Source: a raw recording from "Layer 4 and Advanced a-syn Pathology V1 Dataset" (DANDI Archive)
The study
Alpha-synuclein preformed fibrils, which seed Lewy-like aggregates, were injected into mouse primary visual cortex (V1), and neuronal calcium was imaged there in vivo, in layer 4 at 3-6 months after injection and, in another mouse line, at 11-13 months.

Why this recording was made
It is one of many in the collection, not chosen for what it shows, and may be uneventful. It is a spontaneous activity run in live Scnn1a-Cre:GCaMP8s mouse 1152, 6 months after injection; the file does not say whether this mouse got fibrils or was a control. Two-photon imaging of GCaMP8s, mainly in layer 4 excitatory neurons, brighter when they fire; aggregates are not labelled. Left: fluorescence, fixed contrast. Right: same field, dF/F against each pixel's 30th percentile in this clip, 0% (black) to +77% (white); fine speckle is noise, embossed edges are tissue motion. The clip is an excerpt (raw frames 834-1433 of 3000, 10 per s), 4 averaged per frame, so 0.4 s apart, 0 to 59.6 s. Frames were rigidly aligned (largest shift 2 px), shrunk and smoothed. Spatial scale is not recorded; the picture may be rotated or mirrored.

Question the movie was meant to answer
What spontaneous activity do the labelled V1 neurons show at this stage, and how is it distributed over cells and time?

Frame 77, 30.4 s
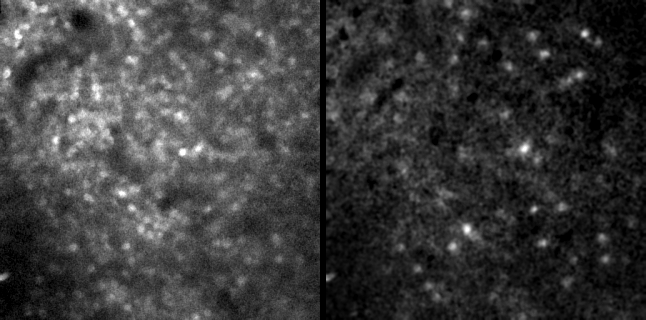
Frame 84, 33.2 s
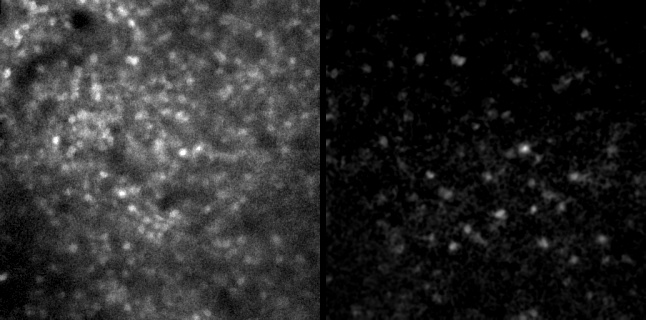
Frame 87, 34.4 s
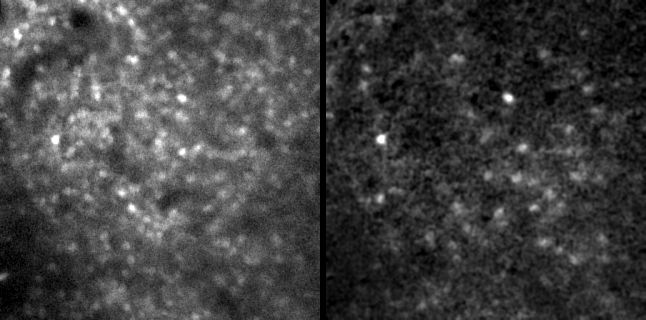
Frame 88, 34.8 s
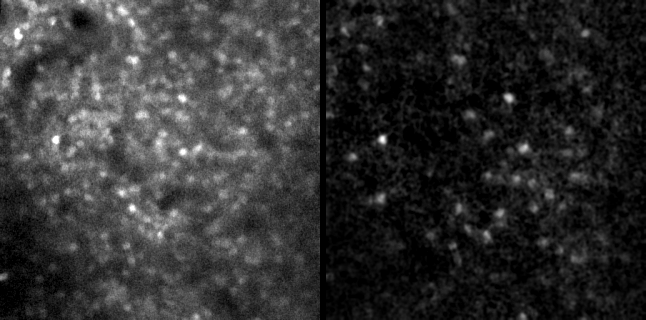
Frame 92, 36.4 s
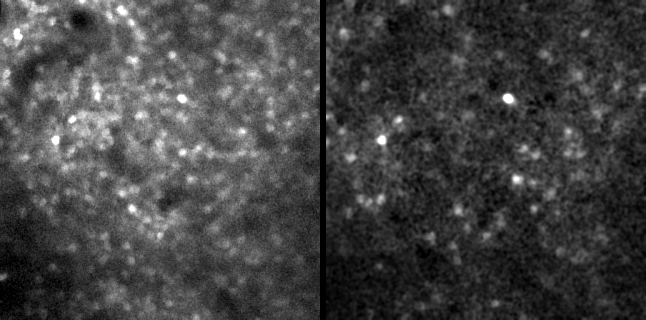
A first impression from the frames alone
Soma-sized dark spots at 30-36 s sit where neurons are bright at other times. Seen: while the haze is raised at 30.4, 32.0, 34.0 and 34.4 s (some also at 34.8-35.6 s), dark soma-sized spots recur at nearly the same places. By eye, several match sites that are bright at other times: one in the upper middle lit at 4.8-10 s, one in the lower dense area lit at 1.6-5.6 and 22 s, one in the upper dense area lit at 22 and 54-56 s, and the site of the long-firing cell of 8-18 s. Inference: a purely multiplicative brightness change would raise these sites with their surroundings, so it cannot be the whole explanation. Either the tissue entered a different focal state for about 5 s, which would make some moderate somatic 'activity' elsewhere in the clip a refocus effect, or these cells lost ongoing calcium while the neuropil rose, as local inhibition could cause. The first is more likely, because paired dark streaks appear near the vessel at 30.4 s. The second would be a suppressed subpopulation that the notes do not consider.

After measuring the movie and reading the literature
Resting neurons look dark when their surroundings brighten
For about eight seconds, a dozen or so cells that glow at other times sat near their own lowest brightness while the tissue around them brightened, so they showed up as dark dots; ordinary pausing of active neurons fits best, but the test that would rule out a small focus drift cannot be run on this clip.

Limits first. The test that would separate a pause in firing from a small focus drift, a structural channel or z-stack, cannot be run. Several measurements went against the pause reading and are given below.

The spots are real. At about 30-35 s soma-sized dark discs recur at fixed places. Of the 12 deepest, 11 lie on blobs brighter than their surround, and all four of the reader's matches to cells bright at other times hold. At most 17 of 207 sites were in a dip at once, against 8.4 expected as a maximum for independent cells. Contrast falls relative to surround, so a multiplicative brightening is excluded.

Raw fluorescence was below the cell's 30th percentile in 9 of 12 sites and not in 3, while all 12 surrounds rose 7-19%. None of the 12 window means fell below the cell's 5th percentile, though on frames 78-81 2 of 13 did so slightly. The dip was under way before the haze rose and persisted when it fell. So these look like cells near rest, seen against a brighter background. Dips fell in 28 of 120 active and 2 of 121 quiet blobs, with the same direction in all 6 movies, though variable cells are bound to dip more.

Against this, fine texture decorrelated in the window even in low-variance pixels, changed along a smooth curve from 25 to 38 s, and quiet blobs changed more than usual, rank 7 of 69 windows. A slow axial drift could do that. I give pausing 57%, focus 27%, active silencing 12%.

Active silencing depends on background subtraction: 2, 6, 9 and 10 of 12 sites fall below their lowest level elsewhere at slopes 0, 0.4, 0.7 and 1.0. Counts as high occur in other selected windows and other movies.

Could processing make it? Averaging four frames, shrinking and excerpting cannot create eight-second dark somata in the fluorescence itself. The 30th-percentile baseline and clipping do shape it: on frames 78-81 only 7 of 13 sites are below that baseline, and 2 of 13 below a 5th-percentile one. The 60 s excerpt makes each cell's true floor uncertain.

Clustered dips also exceed chance in three of five other movies, marginally in a fourth, not in the fifth. Treatment is unknown, so nothing bears on synuclein pathology.

The record does not mention it, and no source paper was found. Nearest opened is PMC5519560, on V1 neuropil dissociating from somata; PMC7318612 shows two-way z-motion effects. Little is new beyond a display caution.

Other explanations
1) Slow axial (focus) drift, the first reader's preferred reading, about 27%, not excluded. For: fine-texture correlation with the rest of the clip was low even in the least variable pixels (0.9848 vs 5th percentile 0.9863; clip minimum near frame 73); rises and falls share a smooth course from about 25 to 38 s in all three pixel classes; rise sites had tight offsets (sd 1.4 s); quiet blobs changed more than usual (rank 7 of 69). Against: no abrupt step; some rise sites step up separately near 25 s; onset/offset clustering not unusual beside other windows; texture change nearly as large at frames 91-100 (3.3-3.9 vs 4.4); vessel area unchanged, a coarse test. Lateral shift was not raised (0.06 px), which does not test axial drift.
2) Active inhibition or a suppressed subpopulation, about 12%. For: concurrent dips while surrounds rose; after subtraction at fitted slopes (median 1.25) the 12 sites were 2.5-2.9% below the 2nd percentile elsewhere, 8 of 12 by more than 3% at frame 71. Against: with fixed slopes, equal or larger counts (up to 10 of 12) occur in other windows of this clip, up to 12 of 12 in other movies; no subtraction gives 2 of 12.
3) Noise or pure display artefact, about 4%: noise is rejected for the spots; baseline choice and clipping shape how they look.
4) Purely multiplicative brightening: rejected, since ratio to surround falls (1.40 to 1.13 at (183,45)).

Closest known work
Nearest opened: PMC5519560: V1 layer 2/3 neuropil is coherent over at least 200 um, dissociates from somata and needs correction (factor 0.6). Same: background and somata move separately. Differs: mainly stimulus-driven, layer 2/3, no dark somata described in the passages read. Left as new: only the demonstration that a percentile dF/F display turns resting cells dark under raised background, a methods point.
PMC7318612 (opened): z-motion in mouse V1 dims some regions and brightens others together during running, as in rival 1; it images synapses and says ~10 um somata change relatively little over a few microns. PMC4451462 (opened): motor cortex L5B, 17 of 45 cells suppressed and 24 enhanced in movement; other area, layer and method. PMC5030095 (opened): behavioural-state modulation in V1 layers 2/3 and 4, excitatory cells largely non-responsive to locomotion in darkness. PMC8643497 (opened): fibril-seeded mice, raised spontaneous activity and synchrony in somatosensory layer 2/3; no such suppressed periods in the passages read. PMC5823956 (FISSA, not opened; abstract): neuropil contamination of soma signals.

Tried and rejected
Lateral registration and patch shifts as cause (no excess). Whole-image sharpness (low but inside the outside 5-95% range). Global dimming of bright blobs (median -0.007). Onset/offset concurrency as a focus test (uninformative). Same-mouse movies as a z-stack stand-in (no registration). Spearman of dip depth against activity (null, rho 0.03, p 0.64; active cells both rise and fall). Below-floor tests at slopes 0-1.0 with a selection-matched comparison (not exceptional). Not runnable: 10 Hz traces, all 3000 frames, structural channel, z-stack, running or pupil data.

